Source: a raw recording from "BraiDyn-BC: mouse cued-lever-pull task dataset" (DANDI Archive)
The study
Head-fixed mice with GCaMP6s in excitatory neurons were imaged across the dorsal cortex while learning, over 15 sessions, to pull a lever after a tone for water. The collection was made to relate cortex-wide activity to movement and to behavioural change during learning; the same mice were also imaged at rest.

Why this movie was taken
It is an awake resting-state recording before the first training day, female VG1-GC#122 (VGluT1-Cre::Ai162, 152 days). No tones or rewards; the lever is free to pull. Wide-field view through intact skull: population signal, not single cells. Olfactory bulbs top, visual cortex bottom, left hemisphere left. Left panel: blue-excited fluorescence, fixed contrast. Right panel: blue minus violet dF/F against each pixel's 25th percentile in this clip, -7.2% (black) to +39.9% (white); some blood-flow signal remains on vessels. Excerpt 0-59.4 s, 199 frames, each averaging 9 raw frames (about 0.3 s), so faster events are blurred. Motion-corrected by the authors; spatial scale not recorded. Logged lever pulls: 0.0-2.4, 13.5, 34.2, 40.9, 59.0 s; many lick-sensor contacts, longest 12.7-30.5 s; load-sensor movement in 2 s means.

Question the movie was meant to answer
Without cues or rewards, how does activity vary across the dorsal cortex over time, and does it relate to the animal's spontaneous movements?

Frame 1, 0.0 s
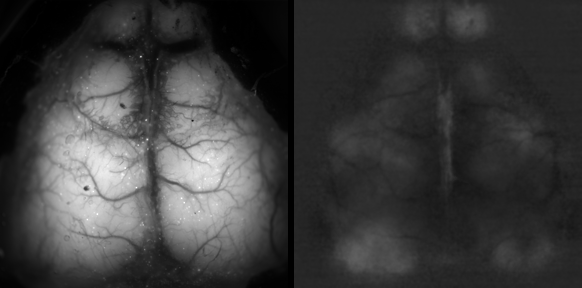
The excitatory neurons of the dorsal cortex and olfactory bulbs carry GCaMP6s, which brightens when spiking and synaptic input let calcium into the cell. Each patch therefore sums many cells, probably weighted toward superficial layers and neuropil, and GCaMP6s decays slowly enough that the signal trails the spiking. Frontal motor areas, lateral somatosensory areas and posterior visual areas are linked by long-range axons, across the callosum and through the thalamus. In other awake mice, movement and arousal strongly drive this network even without a task. Here, before any training, the question is whether spontaneous lever pulls, licking and body movement have the same reach.

At the start most of the cortex sits near its low reference level, although a lever pull is being logged. Activity is modest and regional: both olfactory bulbs are raised, perhaps by sniffing, and so are the posterior visual areas, more strongly and broadly on the left. Weaker patches lie in lateral, probably somatosensory, cortex on both sides, while frontal motor cortex is only faintly raised. The pull thus coincides with no cortex-wide activation in this frame, though calcium may still be rising or decaying. The midline streak follows the sagittal sinus, so it is probably residual blood signal rather than neuronal firing.

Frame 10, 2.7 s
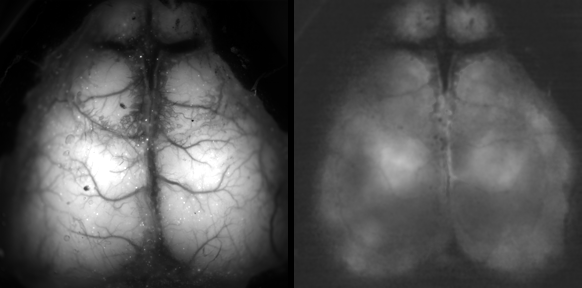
The cortex switches within about half a second from a quiet, patchy state to broad activation of both hemispheres. While the lever pull is still logged, the visual and somatosensory signals from the first frame fade by 1.2 s, leaving a small left lateral patch. Posterior visual areas then rise on both sides at 1.8 s. By 2.4 s, as the pull ends, frontal, somatosensory and posterior areas have risen together. At 2.7 s the strongest response is a pair of medial parietal patches, brighter on the left, probably limb and trunk somatosensory cortex.

Holding the lever thus recruits little cortex, whereas its end coincides with a strong response. Letting go, perhaps with a body movement, could send touch and limb-position signals through the thalamus, while arousal lifts the wider network. Timing alone cannot separate these. The patches also brighten in the blue-excited image, and this fast, focal rise fits calcium better than slower blood flow, though slight brain motion may sharpen the midline edges.

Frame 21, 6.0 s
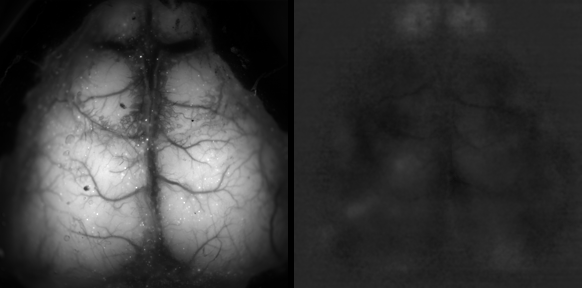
The burst after the pull peaks, then shuts down across both hemispheres within about three seconds. By 3.3 s the right medial parietal patch has nearly caught up with the left, and posterior visual cortex peaks too. Both sides probably share sensory, callosal and arousal input, although the left started stronger.

The decline is uneven. Signal drops by 3.9 s, then the medial patches and frontal cortex partly hold while a left lateral, probably somatosensory, patch brightens briefly near 4.8 s. Simple GCaMP6s decay would not produce that local rise, so some firing probably continued after lever release, perhaps driven by ongoing movement. The cortex then darkens quickly, and at 6.0 s only the olfactory bulbs and faint left parietal and posterior traces remain.

Parts of frontal and lateral cortex end below reference. Firing may have fallen, but incompletely corrected blood flow, which lags activity, could add to this: surface vessels stand out darker from 4.8 s.

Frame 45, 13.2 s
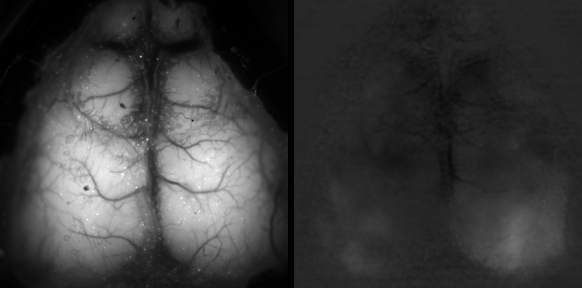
With no lever pull logged, the cortex does not stay quiet after shutting down: regional networks become active in turn, separated by shutdowns about two seconds apart. Anterolateral cortex first falls well below reference at 7.5-7.8 s. At 8.4 s, lateral somatosensory cortex, probably including whisker areas, rises on both sides together with medial frontal cortex. In other mice, whisker sensory and motor areas are linked and co-active during whisking, but whisking is not reported here. By 9.6 s activity favours paired anterolateral strips, perhaps face and mouth cortex. After a second dip at 10.2 s it is broad at 10.8 s, but spares the medial parietal areas active after the first pull. Both rises fall within brief lick contacts and the dips fall between them, so mouth or paw movement may take part.

Anterolateral cortex drops again at 12.0 s, over a wider area on the left. Reduced firing is likely, although lagging blood flow may deepen each dip.

Right visual cortex then rises from 12.6 s and dominates at 13.2 s, just before the logged pull and about when prolonged lick contact begins. Frontal cortex remains low. The one-sided response could reflect visual input or internal activity.

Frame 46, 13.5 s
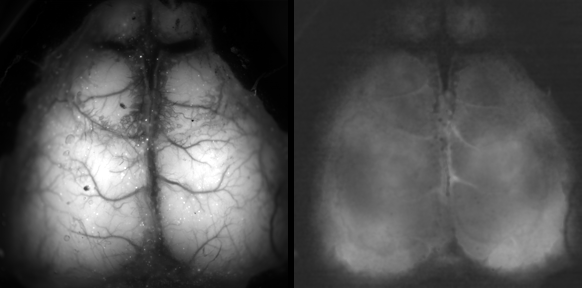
Cortical excitatory neurons switch from a mainly right visual response to broad activation of both hemispheres within one 0.3 s frame, as the second pull is logged. Left visual cortex joins the right, medial parietal, probably limb and trunk, cortex rises on both sides, and frontal cortex and the olfactory bulbs rise more weakly. Lateral patches, perhaps whisker cortex, lag behind, so the recruitment is uneven.

Such a near-simultaneous rise suggests shared drive, probably arousal plus motor and limb-sensory signals, rather than slow spread from visual cortex. Prolonged lick contact began about 0.8 s earlier, so the pull or an accompanying body movement matches the timing better, though one event cannot show cause.

Parietal and visual cortex also brighten in the blue-excited image, supporting calcium entry. However, the sinus and its veins flip from dark to bright, so brain motion or a sudden blood-volume shift may add to the uniform part of the rise.

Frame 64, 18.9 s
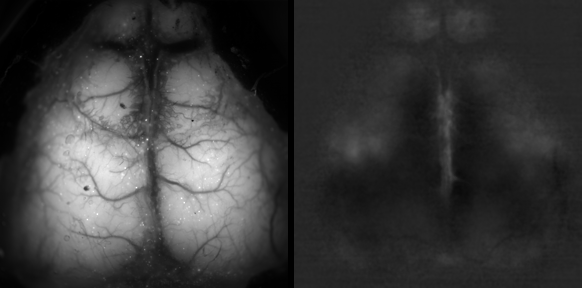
After the second pull, excitatory activity does not simply fade: the cortex fires in two strong waves about two seconds apart, then quietens region by region. The first wave peaks at 13.8-14.1 s in medial parietal, probably limb, cortex and right visual cortex. Signal dips only partly, then a second, equally strong wave peaks at 15.6-15.9 s, now favouring lateral somatosensory and visual cortex, with left visual highest. No pull is logged then, but the load sensor averages more than twice the session mean over 14-16 s, so vigorous body movement, with touch, limb-position signals and arousal, probably sustains the firing. By 17.1 s little remains except in visual areas, mainly the left.

Visual cortex then fires again without a logged pull: at 18.0 s both sides surge within one frame, right more than left, while the medial parietal patches stay low. Measured body movement is back just below average, so visual input or arousal is more likely than a large movement. By 18.9 s visual cortex is back at reference and the medial areas are just below it, leaving faint lateral patches, stronger on the left. That drop seems fast for GCaMP6s decay alone, so blood flow may add to it.

Lick contact persists throughout, so contact alone cannot explain these swings; it may even reflect resting on the sensor rather than licking.

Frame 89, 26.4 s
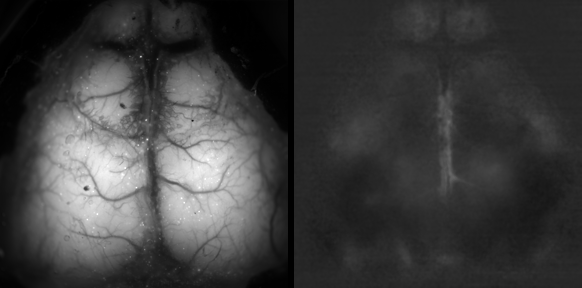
Without a logged pull, the excitatory network surges at least twice more, recruiting a lateral ring of cortex rather than the medial parietal areas active around the pulls. Posterior cortex first dips below reference at 19.2 s. At 20.1 s frontal and lateral somatosensory cortex rise on both sides with visual cortex, most strongly on the right. By 21.3 s a left lateral, perhaps whisker, band dominates. The second surge starts in visual cortex: at 22.2-22.5 s the left side is about two and a half times as strong as the right, and the ring peaks about half a second later as the visual signal falls.

The low medial parietal signal in both surges fits little limb input, and the load sensor stays below its session average. Whisking or face movement, or internally generated activity, could drive the ring; continuous lick contact cannot settle which. The olfactory bulbs dim during both surges and recover between them, which argues against a uniform brightness artefact, though blood flow may contribute.

Activity then shrinks to a left lateral patch and small visual patches at 24.0 s, with a faint midline band over medial parietal and probably retrosplenial cortex at 24.6 s. By 26.4 s only faint lateral and right medial parietal signals remain: prolonged lick contact continues while most of the cortex is quiet.

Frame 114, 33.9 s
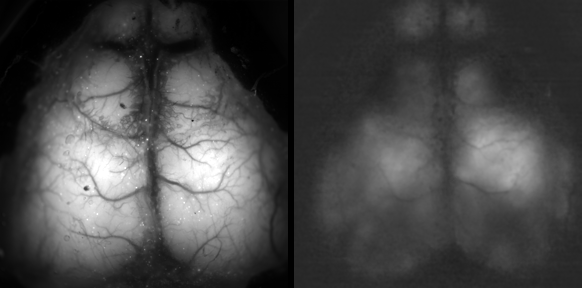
The excitatory network switches from lateral-ring activity to strong, sustained recruitment of medial parietal, probably limb and trunk, cortex. The ring returns at 27.3 s, strongest in left lateral cortex, and more weakly at 30.0 s, after right visual cortex brightens. Both parietal areas then jump from 30.9 s and peak near 31.5 s, soon after prolonged lick contact ends at 30.5 s and well before the pull at 34.2 s. The load sensor reads well above average over 30-32 s, so this recruitment accompanies real body movement without a pull; posture change, limb movement or grasping the lever could drive it.

Both sides dip at 32.4 s, then rise again by 33.0 s, now more on the right, which spreads laterally while a right frontal, perhaps motor, patch appears. Because limb pathways cross, this may reflect greater use of the left limbs. The right response persists to 33.9 s, and its second rise implies renewed firing rather than slow indicator decay. Parietal cortex also brightens in the blue-excited image, supporting calcium entry, though the fading sinus signal suggests blood-volume change contributes.

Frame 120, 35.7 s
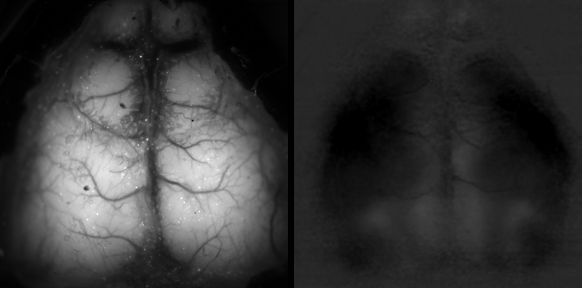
A cortical response already under way broadens around the logged pull, then excitatory activity collapses across both hemispheres. Lateral, perhaps whisker, cortex and left frontal cortex, weak until then, begin to rise at 33.9 s as lick contact resumes, and grow on both sides at 34.2 s as the pull is logged. Medial parietal signal does not grow meanwhile, and the right side starts to fall. Parietal recruitment thus belongs to what preceded the pull, perhaps posture or reaching; the added signals are probably motor, whisker or face activity, or arousal, and may begin just before the pull rather than follow from it.

The decline is fast: by 35.1 s most of the excess is gone, and parietal cortex dims in the blue-excited image too, supporting a fall in calcium. Anterolateral cortex then drops furthest below reference, as in earlier shutdowns. Because it was not the most active region, blood flow simply following local activity explains the dip poorly; reduced firing is plausible, but incomplete correction remains possible.

Small paired patches in posterior, perhaps lateral visual, cortex stand out from 35.4 s, first on the left, so the shutdown is not uniform.

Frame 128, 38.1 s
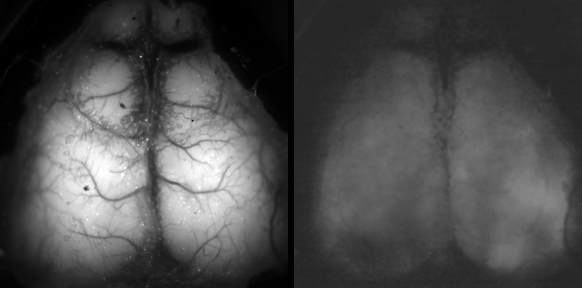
The excitatory network restarts from its shutdown without a logged pull, first through paired local areas and then across both hemispheres. The anterolateral dip deepens at 36.0 s, then largely lifts by 36.6 s. Such a quick recovery favours resumed firing over slow blood flow alone.

Medial frontal and lateral somatosensory patches then rise together on both sides, clearest on the left at 36.9 s, while visual cortex and the olfactory bulbs stay below reference. This repeats the 8.4 s pairing and fits linked whisker motor and sensory cortex, so whisking is a reasonable guess.

By 37.5 s activity has shifted posteriorly on both sides, with right visual cortex leading at 37.8 s. At 38.1 s nearly all cortex is raised, most strongly in right lateral and visual areas, while left visual cortex lags and the bulbs barely rise. Lick contact begins at 37.2 s, after the first patches and before the broad rise, whereas the load sensor reads only about a third of its average over 36-38 s. Arousal or a small mouth or paw movement therefore fits the shared drive better than a large body movement; blood volume may inflate its uniform part.

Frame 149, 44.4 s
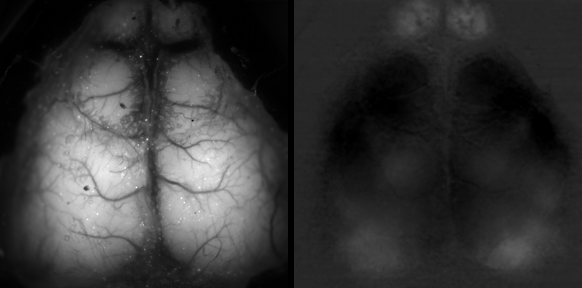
Excitatory activity passes through three surges, the second around the fourth pull, then collapses. The broad surge grows to 38.4 s with paired anterolateral strips, perhaps face and mouth cortex, strongest on the left; these outlast the rest at 39.0 s. By 40.2 s the lateral ring and right visual cortex are strongly active, and right visual cortex nears the top of the dF/F scale at 40.5 s, before the pull logged at 40.9 s, so preparation, other movement or arousal probably contributes. Lick contact runs from 37.2 to 43.4 s and the load sensor is above average over 40-42 s, so the mouse was moving around the pull. The bright sinus suggests blood-volume change adds to the rise.

By 41.1 s left medial parietal, probably limb, cortex has joined. Activity dips, then both parietal areas and left visual cortex rise again, peaking at 42.9 s. This third rise, also visible in left parietal blue-excited fluorescence, implies renewed firing, perhaps from release or a posture change; left dominance may reflect greater right-limb input.

After contact ends, frontal and anterolateral cortex lie deepest below reference by 44.4 s, while visual patches persist and the olfactory bulbs stay high, perhaps with sniffing. The shutdown is therefore regional, although delayed blood flow may deepen the dip.

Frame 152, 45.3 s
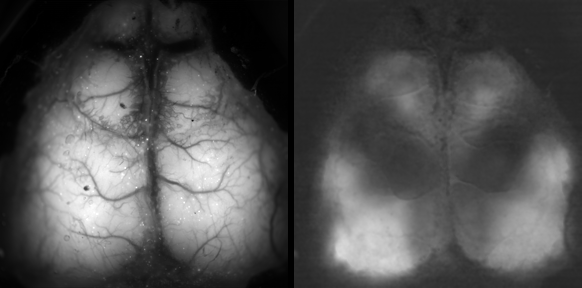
Visual cortex leads the network out of its shutdown, and the lateral ring reactivates on both sides without a logged pull. At 44.7 s the cortex is still quiet: the parietal and right visual remnants fade, and the lateral dip widens. Within one 0.3 s frame, at 45.0 s, both visual areas surge, left more than right, joined by adjoining lateral, perhaps whisker, cortex and weakly by medial frontal cortex. By 45.3 s visual cortex has nearly plateaued, while the lateral and frontal patches keep growing.

Medial parietal, probably limb, cortex stays low between them, and the load sensor reads under half its average over 44-46 s, so strong limb or body movement is unlikely. A brief lick contact is logged from 45.2 s, just after the surge begins. An arousal shift with whisking or face movement could recruit these areas together, and visual input could favour the posterior lead; whisking and pupil were not recorded.

Left visual cortex also brightens in the blue-excited image, supporting calcium entry. The olfactory bulbs dim as cortex rises, as in earlier ring surges, so their activity is not simply tied to cortical activation, although blood flow may contribute.

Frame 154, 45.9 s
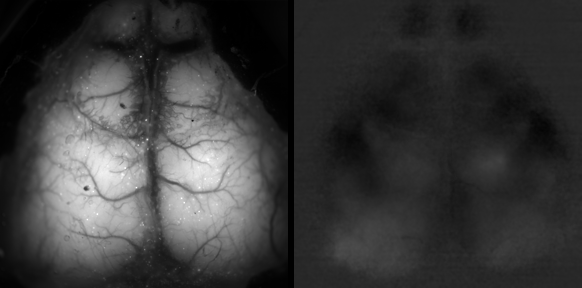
The lateral-ring surge ends almost as abruptly as it began. Visual cortex loses much of its excess signal by 45.6 s, left still strongest, while frontal and lateral, perhaps whisker, cortex fade on both sides; by 45.9 s only weak visual traces remain. Left visual cortex also dims in the blue-excited image, supporting falling calcium. Excitatory firing probably dropped across the ring together, as if a shared drive had been withdrawn, but GCaMP6s normally clears more slowly, so motion or blood-volume change may exaggerate the collapse.

A small right medial parietal, probably limb, patch emerges at 45.6 s and outlasts the ring without a logged pull. Its local persistence fits firing from left-limb movement or posture, though neither is confirmed.

Anterolateral cortex again falls furthest below reference. The olfactory bulbs now dim with the cortex rather than recovering, which weakens the earlier pattern of opposite changes; reduced sniffing is possible, but so is a shared optical effect.

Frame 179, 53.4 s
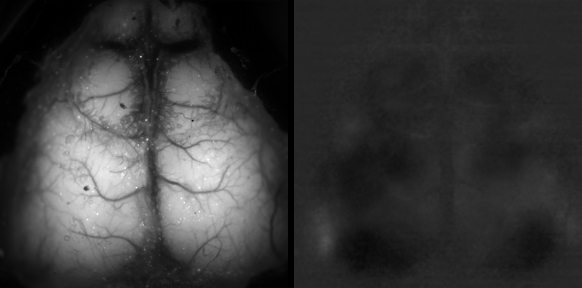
Excitatory activity sinks further, flickers briefly, then shifts forward: frontal and anterolateral, perhaps face and mouth, cortex surges while visual cortex is suppressed. The shutdown is deepest at 46.8 s, when nearly all cortex and the olfactory bulbs lie below reference and measured body movement is a fifth of its average. A short rise follows at 47.7 s in frontal, anterolateral and lateral cortex on both sides, during a lick contact. By 48.3 s it has shrunk to faint anterolateral strips, and the cortex is low again until 49.2 s. A right lateral, perhaps whisker, patch appears at 49.8 s.

Frontal and anterolateral areas then rise strongly on both sides, peaking at 50.7 s without a logged pull; visual cortex stays at reference and falls below it by 51.0 s. Lick contact runs from 49.8 to 52.8 s, so face or mouth movement is a likely driver, though brighter vessel lines suggest blood volume contributes. The opposite visual change argues against a uniform artefact, and shows that widespread activation need not include visual cortex.

Medial parietal areas join a second peak at 51.6 s, where a ring surrounds a slightly dimmer left core, perhaps limb cortex whose neighbours are more active. By 52.2 s the left anterolateral strip outlasts the right. Activity rises once more at 52.8 s, then most cortex is quiet at 53.4 s, with visual cortex low and a left posterolateral patch, perhaps higher visual or auditory cortex, persisting.

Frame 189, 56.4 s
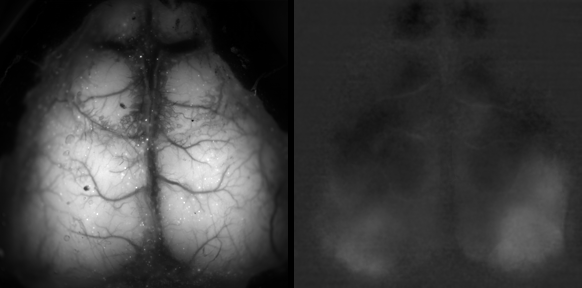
Visual cortex goes from suppressed to the most active region, after a brief surge around its border and a shutdown of both hemispheres. At 54.0 s, during a short lick contact but without a logged pull, paired patches just in front of visual cortex, perhaps higher visual or posterior parietal areas, lead a broad rise while the right visual core stays low. Neighbouring areas can therefore be engaged while this core is not, perhaps through different inputs or local inhibition.

By 54.9 s, after contact ends, most cortex is below reference, deepest in anterolateral and right visual areas. Activity then restarts locally: a right lateral, perhaps whisker, patch and a right medial frontal spot strengthen by 55.8 s, alongside left posterolateral cortex. These precede the contact that resumes at 56.0 s. By 56.4 s both visual areas are raised, the right more strongly and joined to lateral cortex. Visual input or rebound from suppression could explain this, while little body movement is measured.

The olfactory bulbs are lowest as cortex recovers, which fits reduced sniffing and argues against one uniform optical effect, though regional blood-flow differences may contribute.

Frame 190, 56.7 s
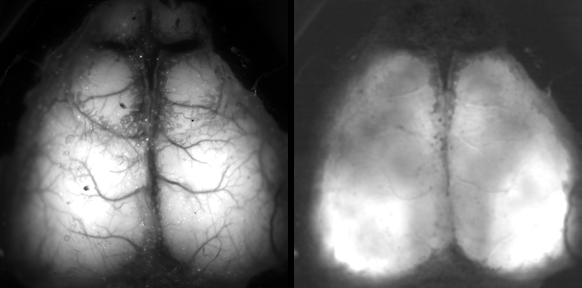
Excitatory neurons across both hemispheres now activate almost together: within one 0.3 s frame a modest visual signal becomes a cortex-wide surge. It is strongest where activity was already rising. Right visual and adjoining lateral cortex reach the top of the dF/F scale, and left visual and posterolateral cortex catch up. Frontal and medial parietal areas rise less, and left anterolateral cortex, among the lowest before, lags well behind the right. This suggests a shared drive added to the regional pattern rather than slow spread from visual cortex.

No pull is logged until 59.0 s, and the load sensor averages half its session mean over 56-58 s, so sustained body movement is unlikely, though a brief twitch would be averaged out. Lick contact began at 56.0 s; a small mouth or paw movement or an arousal shift is a likely guess. Some GCaMP6 lines show abrupt, abnormal discharges, but these were mainly anterolateral, usually weaker in visual cortex, and were not seen in mice with VGluT1-driven (Slc17a7-Cre;Ai95) GCaMP6f (PMC5604087). The posterior peak here argues against that reading without excluding it.

Posterior and parietal cortex also brightens in the blue-excited image, supporting calcium entry. The olfactory bulbs only return to about reference, arguing against a general illumination change, though blood volume may inflate the uniform part.

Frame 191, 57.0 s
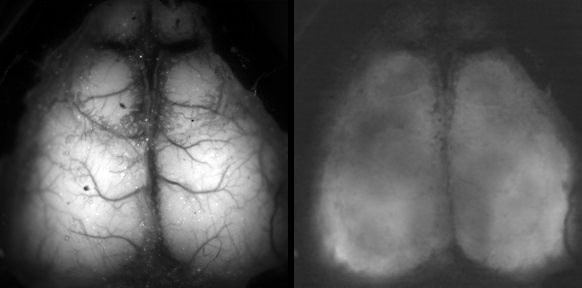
Excitatory activity falls across both hemispheres as abruptly as it rose: within one 0.3 s frame, visual and lateral cortex drop from the top of the dF/F scale to a moderate level. The surge therefore peaked very briefly, probably as one synchronous volley rather than sustained firing, with inhibition or loss of a shared drive ending it. Posterior cortex also dims in the blue-excited image, supporting falling calcium. GCaMP6s normally clears more slowly, though, so motion or blood volume, hinted at by vessel edges that stood out at the peak and now fade, may exaggerate the drop.

The regional pattern survives. Right lateral and visual cortex and the outer rim of left visual cortex remain highest, and left anterolateral cortex lowest, as expected if a brief common drive rode on slower local activity. The olfactory bulbs rise slightly as cortex falls.

So brief and large an event keeps an abnormal discharge possible, but ordinary arousal or unlogged movement still fits.

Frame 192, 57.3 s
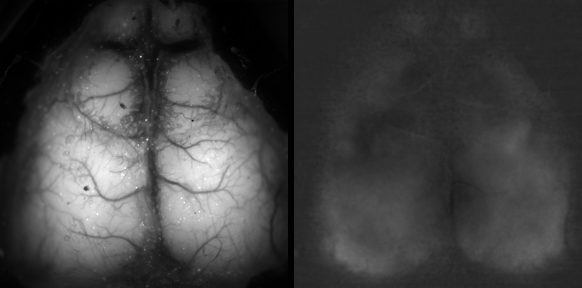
Excitatory activity completes its collapse: the shared component of the surge is gone about 0.6 s after its peak, leaving weak local activity. Frontal and much of medial parietal cortex return to near reference on both sides, and blue-excited fluorescence dims across the cortex, supporting falling calcium. The drop is still fast for GCaMP6s, and the dark sinus and its right branch suggest that blood volume contributes.

What remains is regional. A small right patch at the front edge of medial parietal cortex, perhaps forelimb cortex, now stands out from its surroundings, while right visual cortex and the left posterolateral rim stay modestly raised. This patch lies well in front of and medial to the lateral, perhaps whisker, area that was active before the surge, so it is a newly exposed local drive rather than a remnant of that earlier activity. Left anterolateral cortex and the right posteromedial strip, perhaps retrosplenial, fall to near reference.

The olfactory bulbs stay faintly raised, so they do not share the cortical shutdown. With no pull logged and lick contact already under way, the trigger remains unknown.

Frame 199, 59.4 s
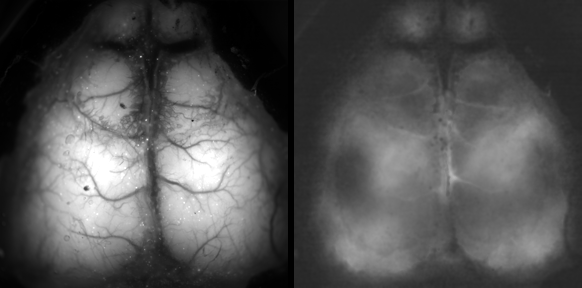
Excitatory cortex goes from shallow quiet to broad activation of both hemispheres as the fifth pull is logged at 59.0 s. The earlier shutdown first completes: frontal and anterolateral cortex fall below reference at 57.6 s, though less deeply than in earlier shutdowns, and visual remnants fade by 58.2 s. By 58.5-58.8 s only a faint patch at the front edge of left medial parietal cortex, perhaps forelimb cortex, stands out, just before the pull.

By 59.1 s nearly all cortex rises, visual areas leading, mainly on the left. The sinus and its veins brighten as strongly as cortex, so blood-volume change or motion from the pull probably inflates this first step; the load sensor is above average over 58-60 s. At 59.4 s the vessels dim slightly while both medial parietal, probably limb and trunk, areas grow and also brighten in the blue-excited image, which supports calcium entry. Their rise after the pull fits touch and limb-position feedback, while left lateral, perhaps whisker, cortex stays low.

Across the clip, pulls usually accompany broad or parietal recruitment, but comparable surges without pulls show that logged pulls explain only part of the activity.

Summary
Excitatory neurons in the dorsal cortex form regional networks linked by long-range, callosal and thalamic connections, and GCaMP6s reports their summed activity. In this resting mouse the cortex alternated between near-quiet and surges, usually lasting up to a few seconds, with shifting regional patterns. The pull logged at 0.0-2.4 s recruited little cortex until it ended; medial parietal, probably limb and trunk, areas then peaked at 3.0-3.3 s. They rose again at 13.5-14.1, 30.9-33.9, 41.1-42.9 and 59.4 s. The longest strong activity, two waves at 13.8-14.1 and 15.6-15.9 s, coincided with the largest measured body movement. Between pulls, a lateral ring, perhaps whisker and face cortex, became active with frontal and often visual areas (20.1, 22.8, 45.0 s). At 50.7-51.0 s frontal and anterolateral areas surged while visual cortex fell. The sharpest surge came at 56.7 s and was mostly gone by 57.3 s. The two hemispheres usually rose together but unequally, which suggests shared drive, probably arousal or movement, added to local inputs. Fast onsets and matching blue-excited changes support calcium signals; blood flow probably altered their size.

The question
Largely yes, as a correlation. Cortical activity varies strongly without cues or rewards: compare quiet at 46.8 s, broad activation at 40.8 s, posterior activity at 45.0 s and parietal recruitment at 31.5 s. Mean cortical activity followed the load sensor in 2 s means (correlation about 0.77, strongest in medial parietal cortex, and still 0.68 without the pull bins). The same link was seen in three other resting mice of the dataset (0.41 to 0.95), but was weak in one task clip of this mouse (0.15). Activity was below reference in about 60% of frames without lick contact and 9% of frames with it, and most brief contacts coincided with a surge. Contact may not mean licking: in two other resting mice it was logged mostly together with lever pulls. All five pulls had broad or parietal activity nearby, but its timing differed: after release (2.7 s), at the pull (13.5 s), beforehand (31.5 s, 40.2 s) or just after (59.1-59.4 s). The 45.0 and 56.7 s surges came with little measured body movement. One minute, 2 s movement means and no facial or pupil measurements cannot separate movement, arousal and internal activity.

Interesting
1. Medial parietal and lateral-ring cortex often activated separately (parietal at 31.5 s, with body movement and no pull; ring at 22.8 and 45.0 s, with below-average movement). They may report limb or posture versus whisker or face behaviour. The separation is fairly certain; its meaning is a guess. Paw and whisker video, with sensory mapping of each area, would test it.

2. Anterolateral cortex repeatedly fell furthest below reference (7.8, 10.2, 12.0, 36.0, 44.4, 46.8, 54.9 s), even when it had not been most active, and each time in a gap between lick contacts. If this is face and mouth cortex, its firing may drop when the mouth or paws rest; uncorrected blood flow is the alternative. The pattern is fairly certain, its neural origin less so. Face video, local electrode recordings, and imaging of calcium-insensitive GFP mice would separate these.

3. The 56.7 s surge reached the top of the dF/F scale and halved within one frame. Similarly abrupt, though smaller, surges occur in another resting mouse and in this mouse during the task, often at lever pulls, so a brief twitch or arousal volley is plausible. An abnormal discharge like those in some GCaMP6 lines is less likely, because those are mainly anterolateral (PMC5604087) and this one peaked posteriorly, but it is not excluded. The unaveraged frames could show its true shape; EEG with pupil and paw video could identify its cause.

